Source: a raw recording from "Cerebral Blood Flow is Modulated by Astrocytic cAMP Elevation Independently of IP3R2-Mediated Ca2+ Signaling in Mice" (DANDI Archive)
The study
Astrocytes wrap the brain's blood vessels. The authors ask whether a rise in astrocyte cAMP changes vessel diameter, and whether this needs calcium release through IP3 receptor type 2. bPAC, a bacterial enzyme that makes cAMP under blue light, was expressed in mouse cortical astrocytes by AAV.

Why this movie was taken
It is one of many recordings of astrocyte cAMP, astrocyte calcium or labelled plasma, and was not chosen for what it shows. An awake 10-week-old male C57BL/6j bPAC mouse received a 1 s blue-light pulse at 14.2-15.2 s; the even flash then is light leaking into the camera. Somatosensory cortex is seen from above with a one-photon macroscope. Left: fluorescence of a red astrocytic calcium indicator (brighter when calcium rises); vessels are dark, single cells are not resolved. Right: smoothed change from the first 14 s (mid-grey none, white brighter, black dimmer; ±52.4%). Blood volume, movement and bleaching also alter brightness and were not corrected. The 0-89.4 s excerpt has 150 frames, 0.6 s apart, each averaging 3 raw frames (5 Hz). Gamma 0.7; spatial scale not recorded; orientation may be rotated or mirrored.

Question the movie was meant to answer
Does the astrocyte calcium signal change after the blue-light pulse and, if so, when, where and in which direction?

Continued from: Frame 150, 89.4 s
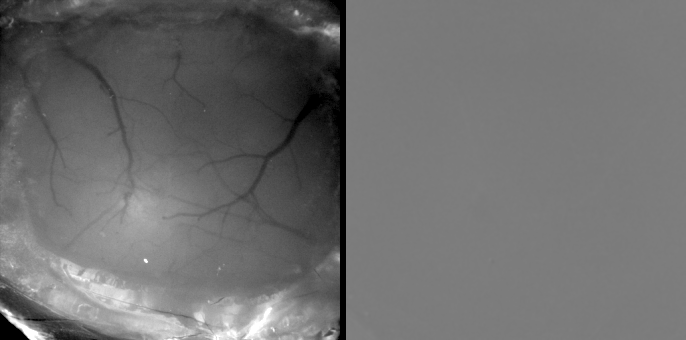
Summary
Astrocytes wrap cortical vessels with endfeet. In other work, much of their calcium release uses IP3 receptors; bPAC instead makes cAMP directly under blue light, and the experiment asks whether this engages calcium. Before the pulse, the cortex wandered by about 6 points, from 2% below to 4% above its average. At 14.4 s leaked light brightened everything, including vessels and bone. By 15.0 s the indicator-bearing cortex had gained more than the lower window edge. After the leak ended, the far side and margins brightened again, and the cortex averaged about 43% up at 16.2-16.8 s. Calcium had therefore probably risen across the astrocyte network. The signal then fell everywhere together, to 37% at 17.4 s, 18% at 19.8 s and 11% at 21.0 s, probably as pumps outpaced release, with slight, brief darkening of the large vessels at about 20-22 s that suggests a little extra blood. A weak, wavering tail faded to about 5% by 41.4 s. Brief lifts near 52, 63 and 70 s came with paling vessels and were probably mainly changes in blood volume. By 89.4 s the cortex was about 2% below baseline, with no visible lasting change in vessel width.

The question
Partly answered. The signal rises after the pulse: cortex-wide, strongest around the lower central-left vessel where it passes the map's 52% limit, highest at 16.2-16.8 s, mostly gone by about 22 s, with no convincing undershoot. The key frames are 15.6-16.8 s, when the brightening outlasts the leak and grows in the outer cortex, and 17.4-21.0 s, when it falls; 15.0 s still overlaps the pulse. Calcium is the likeliest main source because vessel paths brightened less than tissue and part of the growth came in the dark, whereas blue-light brightening of R-GECO1 fades with a half-life under 1 s (PMC3586699). Exact onset is hidden by the leak, but it was under way by 15.0 s. Five other bPAC recordings from the study rise to a similar peak (about 30-54%) at 16.2-17.4 s, including this same mouse under anaesthesia with a 0.2 s pulse, where startle is less likely. All carry bPAC, so none is a control for light itself: the movie cannot show that cAMP caused the rise, or whether IP3 receptor type 2 was needed.

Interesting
First, the central cortex peaked at 16.2 s and the outer cortex at 16.8 s; then all fell together, losing about one-sixth of the remaining signal every 0.6 s at first. That is close to simple clearance after release stops. The later outer peak may reflect less blue light or less bPAC there. I am fairly sure of the time course, unsure of the cause. Test with a noradrenaline sensor, adrenergic blockers and varied pulse lengths.

Second, the vessels separate two kinds of brightening. After the pulse the large vessels lagged behind the tissue, as expected if indicator-bearing cells brighten. In the tail and the lifts at 52.2, 63.0, 70.2 and 78.6 s they paled with the tissue or slightly ahead of it, as expected if absorbing blood decreases. Sideways movement was negligible. Confidence is moderate, since no narrowing was clear. Test with labelled plasma and a calcium-insensitive fluorophore.

Third, the brightest tissue kept extra signal until about 24.6 s, nine seconds after the light. That is too slow for the sub-second blue-light effect measured in R-GECO1, so higher bPAC or indicator levels with slower calcium recovery are likelier. Confidence is moderate for the pattern, low for cause. Test with indicator-only mice and expression mapping.

